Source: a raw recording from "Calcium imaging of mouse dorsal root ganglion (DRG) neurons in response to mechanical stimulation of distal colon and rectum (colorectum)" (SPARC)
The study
The authors remove mouse colorectum with its spinal nerves and dorsal root ganglia (DRGs, T12 to S1), keep them in warm Krebs solution, and record ganglion neurons while stimulating the attached colorectum mechanically, then chemically. The aim is to characterise the chemosensitivity of colorectal afferents and locate them among the DRGs.

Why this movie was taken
It is one of many routine recordings across animals, spinal levels and stimuli. It shows the L1 ganglion of mouse 20200529 (male, 25.8 weeks, zymosan group; the record does not explain the group). VGLUT2 sensory neurons express GCaMP6f, brighter when calcium rises. The stimulus, read from the file name, is probably graded distension (15 to 60 mmHg); onset times are not recorded. "Lyr1" may mean a focal layer. Top: widefield fluorescence, reduced in size. Bottom: same field, aligned, each spot's rise over baseline relative to its surroundings (black none, white 4%), lightly smoothed; it hides field-wide changes, and movement, focus shifts or debris can light it up. 175 frames, 0 to 34.8 s, one in 12 kept, so brief events can be missed. Scale unknown.

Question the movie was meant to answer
Do any neurons in this ganglion change their calcium signal during the recording, and if so where and when?

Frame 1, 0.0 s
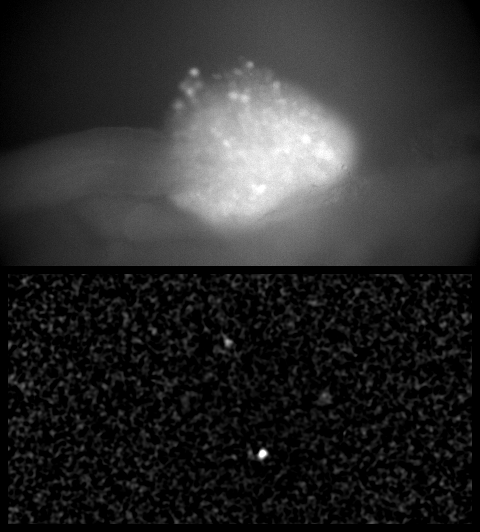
The L1 dorsal root ganglion holds the cell bodies of sensory neurons that link peripheral tissue to the spinal cord. Each is pseudounipolar: one stem axon splits into a branch to the periphery and a branch to the cord. When a peripheral ending is stretched, spikes travel centrally and can invade the soma, where voltage-gated calcium channels open and calcium-bound GCaMP6f brightens. From other work, colorectal afferents reach L1 through the lumbar splanchnic pathway and are a small minority there, so distension should recruit scattered cells rather than the whole ganglion.

The ganglion appears as a glowing oval mass joined to a dimmer nerve or root, with discrete somata resolved mainly along one margin and as brighter spots within the mass. Resting brightness alone does not mean firing, since it also depends on GCaMP6f expression, focus and overlapping cells.

Most neurons are at baseline, but one is not: a bright soma near the lower margin is already clearly raised in the change map. It was probably firing, or recovering from firing, before recording began, either spontaneously or from an earlier stimulus. Two fainter spots, near the upper margin and toward the blunt end, may be weaker activity. A single frame cannot separate these from drift.

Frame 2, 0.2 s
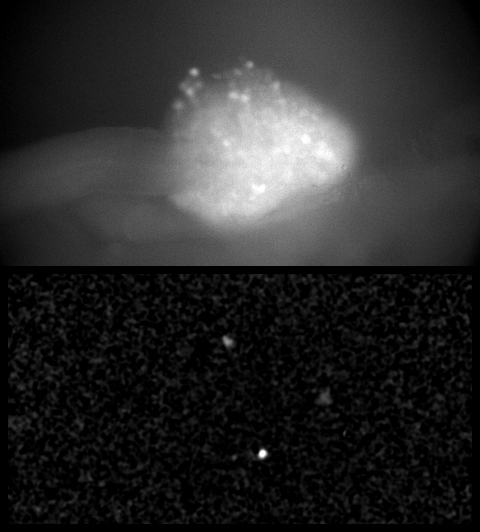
No neuron visibly switches on or off in this fifth of a second. The soma near the lower margin keeps its raised calcium without obvious decline, and the two weaker sites, near the upper margin and toward the blunt end, are still in the same places. Their persistence makes random pixel noise an unlikely explanation. They stand out better mainly because the background grain has dropped, so this is not evidence that their calcium is climbing.

The interval is too short to tell continued firing from recovery. In other neurons, GCaMP6f signals fade over some tenths of a second after a brief burst, and large somata with a heavy calcium load clear it more slowly through pumps and mitochondria. A slow focus shift also remains possible, especially for the two weak sites. The rest of the ganglion stays at baseline, with no sign yet of new neurons being recruited.

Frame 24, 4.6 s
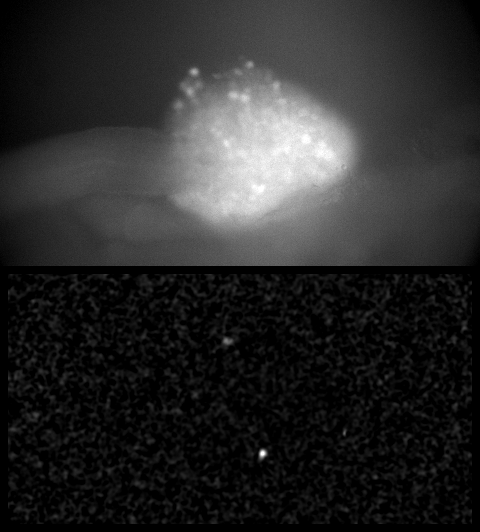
One neuron stays calcium-loaded while a second gives a brief burst. The soma near the lower margin remains clearly raised throughout these 4.4 s, with only a slight sag by the end. In this kind of preparation GCaMP6f separates single spikes at up to 4 per second (PMC6513768), so a signal held this long outlasts a short burst. The cell is probably still firing, with each spike topping up its calcium, or is clearing a large earlier load very slowly.

On the nerve side of it, a small discrete soma climbs from a faint trace at 0.4 s to a rise of about 3% by 0.6-0.8 s, then fades over the next 1.5 s or so. A quick rise and slower loss, confined to one compact spot, fits a short spike volley followed by calcium extrusion. A diffuse patch just beside it brightens at about 0.8-1.0 s and may be a deeper cell.

The weak signal toward the blunt end fades and is lost by about 1.8 s. Its diffuse shape over a cluster of somata fits an out-of-focus transient ending or a small focus shift equally well. The upper-margin site persists, faint, so its activity remains unproven. One brief volley with no known stimulus time is not evidence of a distension response.

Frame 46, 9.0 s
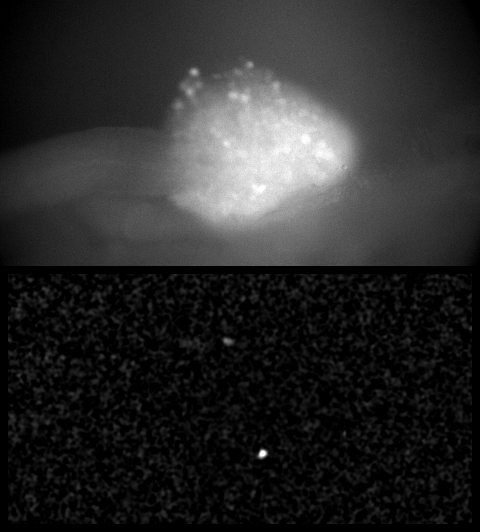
The neuron near the lower margin keeps its calcium high, and no other soma joins it. Its signal does not fall over these 4.4 s and is slightly fuller at the end than at 4.6 s, so the small sag noted earlier was not the start of a recovery. Nine seconds without clear decay makes slow clearance of one old burst unlikely. The map saturates at 4%, but the soma's brightness relative to the tissue around it is as high at 9.0 s as at the start, so the ceiling is not hiding a decline. Ongoing firing, probably spontaneous, would hold calcium at such a plateau if each spike's entry balanced extrusion.

The raised spot covers only one side of a bright, two-lobed patch, so perhaps just one of two touching neurons is active. A local shift in position or focus could also brighten one side, though it would have to hold steady for nine seconds.

The upper-margin site stays faint and flickers, so it remains unproven. With no quiet neuron switching on, there is still no sign of a distension response.

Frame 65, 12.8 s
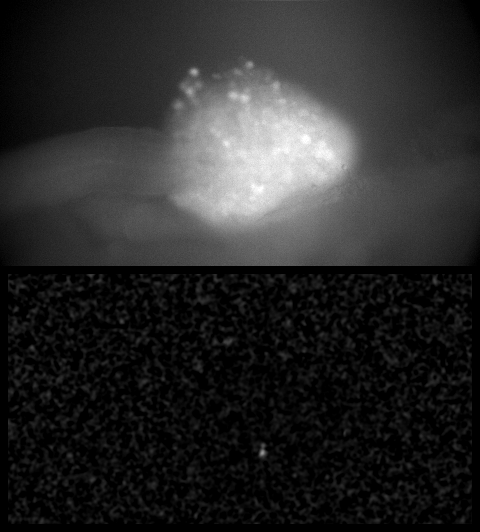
The neuron near the lower margin is now losing calcium. It holds its plateau until about 9.6 s, then declines unevenly, fastest after about 12 s, and the matching lobe of the bright pair dims in the fluorescence view. Its firing has probably slowed, letting calcium pumps and mitochondria outpace entry. A fall over some 3 s is slower than GCaMP6f decay after a brief burst in other neurons, and would suit a tapering spike train or a large calcium load.

The map shrinks the signal to a small remnant by 12.8 s, but the soma itself has dimmed by only about 3% relative to its surroundings. The map's baseline for a cell active this long may include some of its own activity, so the neuron is not necessarily near rest.

Movement explains the fall poorly, because tissue displacement is far below one cell width and other bright somata nearby do not dim with it; a very local focus change remains possible. The upper-margin site has faded gradually throughout, which resembles slow focus drift more than a burst. No quiet neuron switches on, so there is still no evidence of a distension response.

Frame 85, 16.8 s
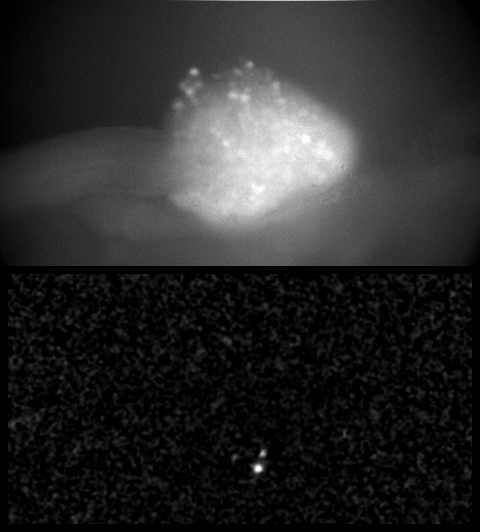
Three neurons near the lower margin raise their calcium almost together. The second neuron switches on just nearer the margin than the first: it is faint at 15.0-15.4 s and climbs to the map's ceiling by about 16.4 s, a build-up that fits a train of spikes adding calcium faster than it is extruded. Within about half a second of its onset the first neuron rises too, and a weaker rise begins at the small soma on their nerve side, the one that fired briefly near 0.8 s, which strengthens further by 16.4 s.

The first neuron had reached its lowest near 13.4 s, only part-way down from its plateau. It partly recovers by about 14 s, jumps at 15.0-15.6 s, then partly fades, so the earlier decline was not a final recovery.

Near-simultaneous onset in three separate somata, with the tissue between them unchanged, suggests a shared drive such as a change in gut pressure or a contraction. Coupling through satellite glia could also link neighbours, but that is a guess, and without a stimulus time chance overlap of spontaneous bouts remains possible. Scattered light explains three compact spots poorly. A diffuse patch beside the nerve-side soma brightens at about 13.8-15.0 s, perhaps a deeper cell. The second soma is not distinct in the fluorescence view and may also lie deeper.

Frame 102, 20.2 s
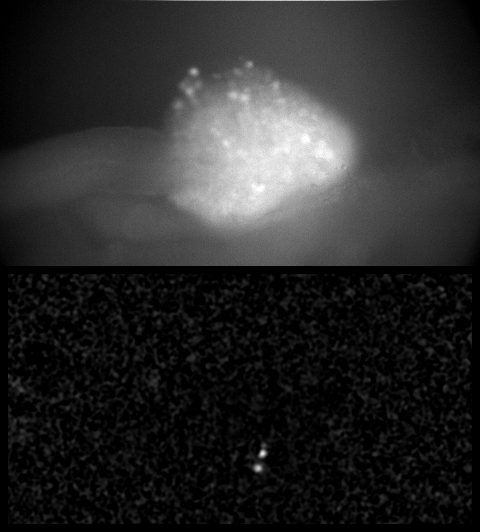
The three lower-margin neurons reach their peaks within about a second of each other and then all weaken. The second neuron peaks near 17.6-17.8 s, the first regains its original plateau level near 18.2 s, and the third, the small soma on the nerve side, peaks near 18.4 s. By 18.8 s each has started down. That fits three spike trains thinning at about the same time, with pumps and mitochondria gaining on calcium entry.

The third neuron loses roughly half its signal within a second and is only a weak trace by 20.2 s. This is its second burst, so its site is a convincing responder. The first drops by about a quarter by 18.8 s and then holds, so it is probably still firing at a lower rate. The second fades steadily, although the map's ceiling conceals the start of its fall until about 19 s.

Three fixed, compact spots with different rates of loss are hard to explain by one shared drift, though local movement remains possible. Their nearly common rise and peak favour a shared drive over fully independent firing, with differing thresholds and adaptation shaping each cell. Without stimulus times it cannot be called distension. The rest of the ganglion shows no clear recruitment.

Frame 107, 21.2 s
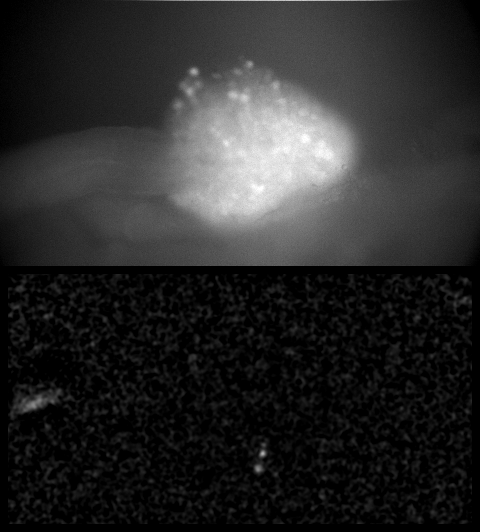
Both active neurons near the lower margin are losing calcium signal. The first still has a strong core at 20.2 s, but it shrinks and dims over the next second, while its neighbour continues the decline that began near 18 s. Neither reaches baseline; in the fluorescence view each soma loses only about 1% of its brightness in this second. Firing in both has probably slowed, so pumps and mitochondria now remove calcium faster than spikes bring it in. The third neuron's remaining trace fades out and no other soma is recruited.

Their shared decline could mean that a common drive is weakening or that their endings are adapting, but a small shift in position or focus could also dim adjacent cells together. Movement is a real concern here: a streak along the nerve's upper edge appears at 20.4 s, nearly vanishes by 20.8 s and returns stronger at 21.2 s. That stop-start pattern along a tissue border fits the nerve shifting better than calcium rising in its axons. Distension tugging on the attached nerve could cause this, but that is a guess.

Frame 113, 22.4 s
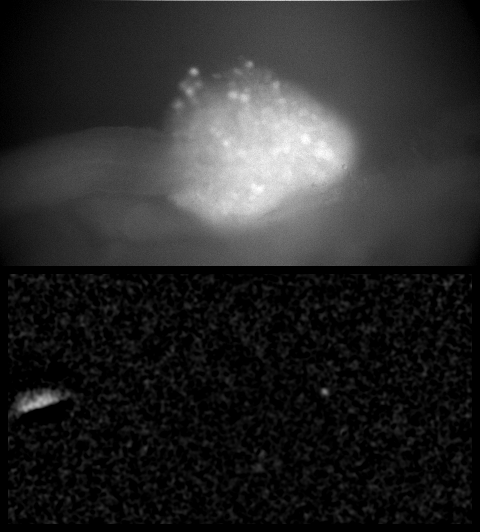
A fourth neuron is probably starting to fire as the pair near the lower margin goes on losing calcium. It lies within the blunt end, on the upper-margin side, where a compact spot is barely visible at 21.8-22.0 s and clear by 22.2-22.4 s. A rise over about half a second fits a spike burst opening somatic calcium channels. With only a few frames of support, it still has to persist or decay like a GCaMP6f transient to be convincing.

The lower pair dims together. In the change map both are almost lost by 22.4 s, yet in the fluorescence view the first soma is still falling steadily, by nearly 2% in this interval, and has not levelled off. The map's zero therefore understates its remaining calcium; the second neuron is closer to rest. Pumps and mitochondria are probably clearing the load with little new entry.

The nerve-edge streak instead waxes, wanes and waxes again, now with a dark band beside it, the paired signature of a shifting border. Because the pair declines steadily through these swings, that movement explains their fade poorly. A shared loss of drive is possible, but without stimulus times neither this nor the new onset can be tied to distension.

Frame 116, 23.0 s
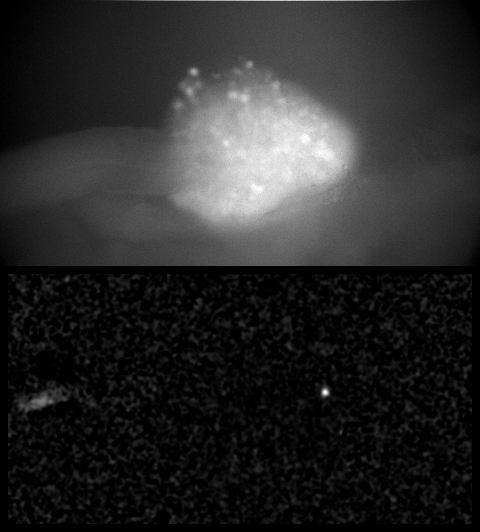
The fourth neuron is still gaining calcium, which makes it a convincing responder. Its compact spot in the blunt end brightens frame by frame from 22.4 s and its core reaches the map's ceiling at 23.0 s. Spikes are probably still arriving faster than pumps can remove the calcium they admit. The rise has now lasted about 1 s, so my earlier reading of a half-second onset caught only its beginning, and it is closer to the second neuron's build-up.

The nerve-edge streak fades by 23.0 s while this neuron keeps brightening. Brighter somata close by stay dark in the map, so tissue movement explains the signal poorly.

The lower pair disappears from the map, but this does not mean both are at rest. The first soma keeps dimming in the fluorescence view, by another 1% or so, so it was still above its resting level and is still clearing calcium; the second has almost levelled off. The strongest activity has passed to a distant cell, perhaps one with a higher threshold or simply firing independently; without stimulus times, distension remains unproven as the cause.

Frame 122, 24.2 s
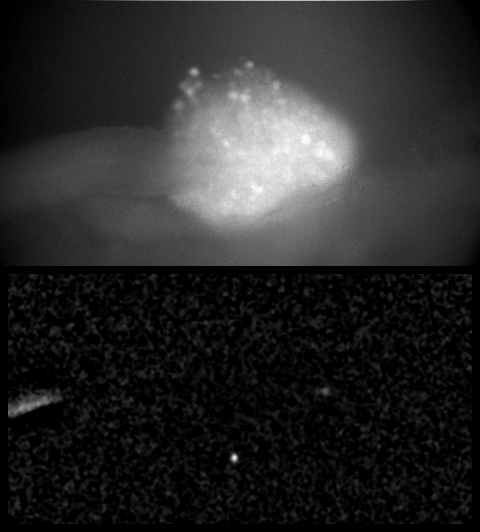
The fourth neuron ends its burst while another near the lower margin starts one. The spot in the blunt end halves within about 0.8 s of its 23.0 s peak and is a faint remnant by 24.2 s. A smooth decay after a slower build-up is what GCaMP6f should show when spikes cease and pumps clear the calcium, so its case as a responder is stronger.

The new burst is barely visible at 23.0-23.4 s, clear by 23.8 s and near the map's ceiling by 24.2 s, so spikes are probably still arriving. It lies on the nerve side of the bright pair, at the third neuron's site. That cell has therefore fired again after its previous signal faded some 2 s earlier, which makes this the third bout at this soma and points to repeated firing rather than a single response. The first neuron goes on dimming slowly in the fluorescence view, so it is still recovering.

The nerve edge keeps shifting back and forth, whereas one soma steadily falls and the other rises, so shared movement explains neither well. Opposite changes in two distant cells suit independent firing, but different thresholds during distension remain possible.

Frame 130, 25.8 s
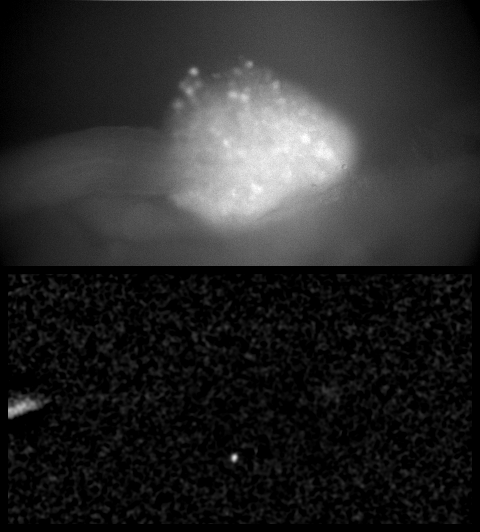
The third neuron, near the lower margin, is holding its calcium high. Its compact spot stays near the map's ceiling from 24.2 to 25.8 s, with no steady rise or fall, and coincides with a small discrete soma in the fluorescence view. Its previous burst lost half its signal within about a second of peaking, so a plateau of at least 1.6 s suggests that spikes are still arriving and calcium entry roughly matches extrusion.

The fourth neuron, in the blunt end, finishes clearing its calcium. Its remnant loses its compact core by about 25.0 s, leaving only a faint, diffuse haze that may be residual calcium, scattered light or a focus change.

The first neuron's slow dimming in the fluorescence view flattens out by about 25.8 s, so it has probably only now cleared the load it built up before the recording, some 7 s after its last peak. That is far slower than either the third or fourth cell and suits firing that tapered off rather than stopped.

The nerve-edge signal shortens toward the far end of the nerve while the active soma holds steady, again separating movement from calcium. No new cell joins, so strong activity has narrowed to one neuron, with no evidence yet tying it to distension.

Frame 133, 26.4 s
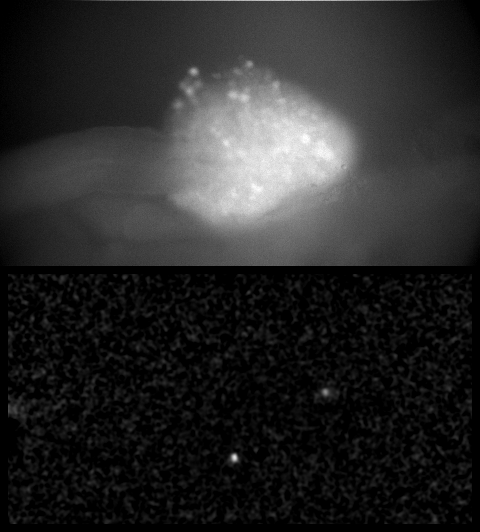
The fourth neuron, in the blunt end, is probably starting a second burst while the third keeps its calcium high. A compact core re-emerges from the faint haze at what appears to be the fourth neuron's site, barely visible at 26.0 s, and strengthens to a moderate level, still below the map's ceiling, by 26.4 s. This fits renewed spiking that admits calcium faster than pumps remove it, about a second after the core of its first burst was lost. The haze around it may be fluorescence scattered from a soma below the focal plane, but that is a guess.

The third neuron stays near the ceiling, so its plateau now exceeds 2 s and it is probably still firing.

The nerve-edge signal shrinks, then nearly vanishes between 26.2 and 26.4 s. The nerve is therefore shifting as the fourth neuron brightens, so a focus change there remains possible, although the third neuron's steadiness argues against movement of the whole ganglion. Two cells bursting repeatedly suits spontaneous firing or a maintained stimulus equally well.

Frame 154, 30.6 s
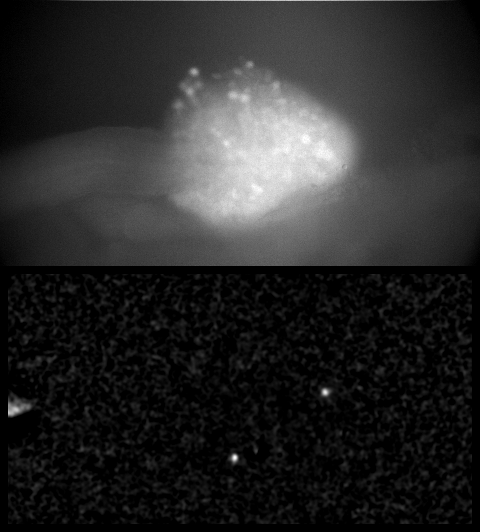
The fourth neuron, in the blunt end, climbs to a stronger level in steps while the third keeps firing with brief lapses. The fourth cell's signal peaks modestly near 26.4 s, 27.4 s and 28.6 s, each time sagging a little, then reaches the map's ceiling briefly at 29.8 s before slipping back by 30.2-30.6 s. Peaks roughly a second apart look like short spike volleys whose calcium only partly clears before the next arrives, so the load ratchets upward.

The nerve-edge signal is essentially absent while the fourth neuron climbs and returns only at about 30.4-30.6 s, which weakens the focus-change explanation I left open.

The third neuron stays high for more than 6 s in all, but loses roughly a third of its signal near 27.4 s and again near 29.0 s, recovering each time within a second and reaching its highest level by about 30 s. Such dips and recoveries need renewed calcium entry, so repeated bouts of firing are more likely than slow clearance. The first two neurons stay silent and no new cell joins. Two distant somata active together could share a maintained stimulus, but their steps do not match, which suits independent firing equally well.

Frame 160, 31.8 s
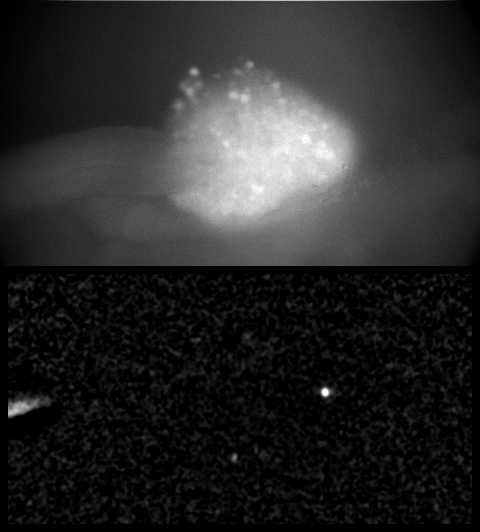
The first neuron, near the lower margin, fires again as the fourth, in the blunt end, surges and the third winds down. Between 31.0 and 31.4 s the first soma brightens by about 5% in the fluorescence view and has just begun to fade by 31.8 s. That jump, the sharpest yet, fits a short, dense spike volley. The change map shows only a faint trace, because its baseline for this long-active cell is set too high. The rise is one compact spot with no dark partner, and brighter somata nearby stay steady, so movement explains it poorly.

The fourth neuron almost doubles its signal from 30.6 to 31.2 s and holds that level, beyond the map's ceiling, so spikes are probably still arriving. Two distant neurons surging within half a second could share a drive, but one coincidence proves little.

The third neuron instead loses about two-fifths of its signal by 31.4 s and then declines more slowly to a faint remnant. Its firing has probably become sparse, leaving pumps and mitochondria to clear the load, which supports the view that its plateau of more than 6 s needed continued firing.

The nerve-edge signal lengthens, with its dark band, so the nerve is shifting again, but opposite changes in the somata argue against one shared movement.

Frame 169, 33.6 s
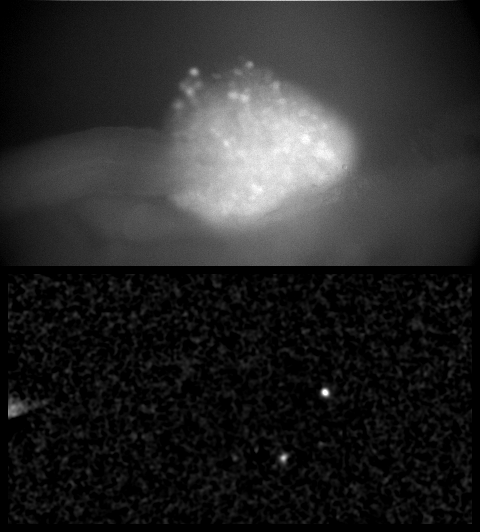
A fifth neuron begins to fire near the lower margin, while the fourth, in the blunt end, keeps its calcium high. The new compact spot lies on the blunt-end side of the first pair, at a site not active before. It is barely there at 32.0 s, faint at 32.2-32.4 s and climbs to a bright core by 33.6 s. A rise spread over more than a second fits successive spikes adding calcium faster than pumps remove it, as in the second neuron. No distinct soma shows there in the fluorescence view, so the cell may lie deeper.

The first neuron clears most of its brief burst over these 2 s. A sharp rise followed by an unbroken decay suggests one volley with no further spikes, and shows how quickly this soma recovers when firing really stops.

The third neuron's remnant fades further, so it has probably stopped firing or nearly so. The fourth stays high but slips slightly after about 33 s, which points to spiking that continues at a somewhat lower rate.

The nerve-edge signal shortens and dims as the new spot grows. A local focus change remains possible, but the fourth's relative steadiness argues against whole-ganglion movement. The recruitment still cannot be tied to distension.

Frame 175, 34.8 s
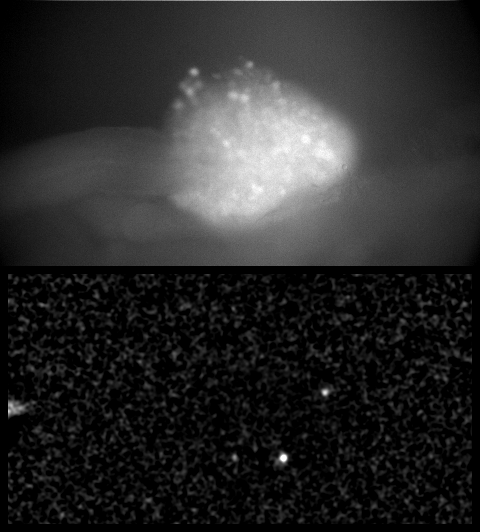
The fifth neuron, near the lower margin, is still building its burst as the recording ends, while the fourth, in the blunt end, begins to lose calcium. The fifth cell's core reaches the map's ceiling by about 34.0 s, and its soma goes on brightening in the fluorescence view, to nearly 10% above its resting level at 34.8 s, so spikes are probably still arriving. A small bright soma now emerges at its site, which makes it a convincing responder.

The fourth neuron stays high until about 34.2 s, then loses about a third of its signal by 34.8 s. Its firing has probably slowed, but recovery is not seen. The third neuron's site brightens over the last two or three frames, in the fluorescence as well as the map. It is probably starting another bout, though the final frame is grainier and the record stops too soon to be sure.

The nerve edge shifts without matching any soma. Overall, about five scattered neurons changed calcium, several of them repeatedly and most near the lower margin. Three rose together near 15 s and two near 31 s, while other bouts were unmatched, so ongoing firing with some shared drive is as plausible as purely independent bursting. Distension cannot be shown or excluded without stimulus times.

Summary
Dorsal root ganglion neurons carry signals from peripheral tissue to the spinal cord. Spikes that invade a soma open calcium channels and brighten GCaMP6f; pumps and mitochondria then clear the calcium. Here about five scattered somata changed by roughly 4-10% while the rest of the ganglion showed no convincing local change. The first, near the lower margin, was already high at 0 s, held a flat plateau to about 9.6 s, fell only part-way by 13.4 s, recovered to its plateau level at 18.2 s, cleared slowly until about 25.8 s, and fired once more, sharply, at 31.0-31.4 s. Its neighbour rose from about 15.0 s, peaked near 17.8 s and faded over the next 5-6 s. The third, on their nerve side, burst at about 0.8 s and 18.4 s, held a fluctuating plateau from about 24.2 to 30.8 s, and was probably starting again at 34.6-34.8 s. The fourth, in the blunt end, peaked at 23.0 s, climbed in steps from 26.4 s, surged at 30.8-31.2 s and began to fall after about 34.2 s. The fifth, near the lower margin, appeared at about 32.2 s and was still rising at 34.8 s. Spike trains probably drove these changes, but spikes were not recorded.

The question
Yes: about five neurons changed calcium, four near the lower margin and one in the blunt end. The movie shows where and when fairly clearly, but answers the question only partly. Field-wide changes are hidden, brief events can be missed, the 4% ceiling hides peak sizes, and the map's baseline hides the weaker activity of the first neuron, which shows only in the fluorescence itself. The best evidence is the compact spots with their own time courses: the first neuron at 0.0 s and reduced at 12.8 s, the fourth appearing at 22.4 s, the third and fourth together at 26.4 s, and the fifth at 34.8 s. The streak at the nerve edge is probably movement, and the faint upper-margin spot, which fades slowly throughout, is probably focus drift. Without onset times, no response can be assigned to distension, nor any cell to the colorectum. Published work with this kind of preparation used four 5-s pressure steps (PMC6513768); no neuron here shows a clear series like that.

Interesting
1. Repeated bouts lasting seconds. The first, third and fourth neurons fired again after pauses. The first and third sites also rise and fall repeatedly in a mucosal-shear recording and in a second distension recording of the same ganglion, and the fourth fires in the shear recording, so much of this activity is probably not specific to distension. It could be spontaneous bursting, perhaps linked to zymosan, or a response to gut contractions. Recurrence: fairly sure; cause: unsure. Test with unstimulated recordings, a cut nerve, and control mice.

2. Partly shared timing. Three lower-margin neurons rose within about half a second near 15 s and weakened together after about 18 s; the first and fourth, far apart, surged together near 31 s as the third fell. They could share input, or neighbours could be coupled through satellite glia. In other mice such neuron-glia coupling was absent at 3 months and appeared in 3-23% of neurons at 8-24 months (PMC9916822); this animal lies between. Low to moderate confidence, as chance overlap or a local focus shift could mimic it. Test with recorded pressure, gap-junction blockers and optical sectioning.

3. Four of the five cells lie near the lower margin. This could reflect a local grouping of afferents, or simply the tissue in focus. Low confidence with so few cells. Test by retrograde labelling from the colorectum and volumetric imaging across several ganglia.

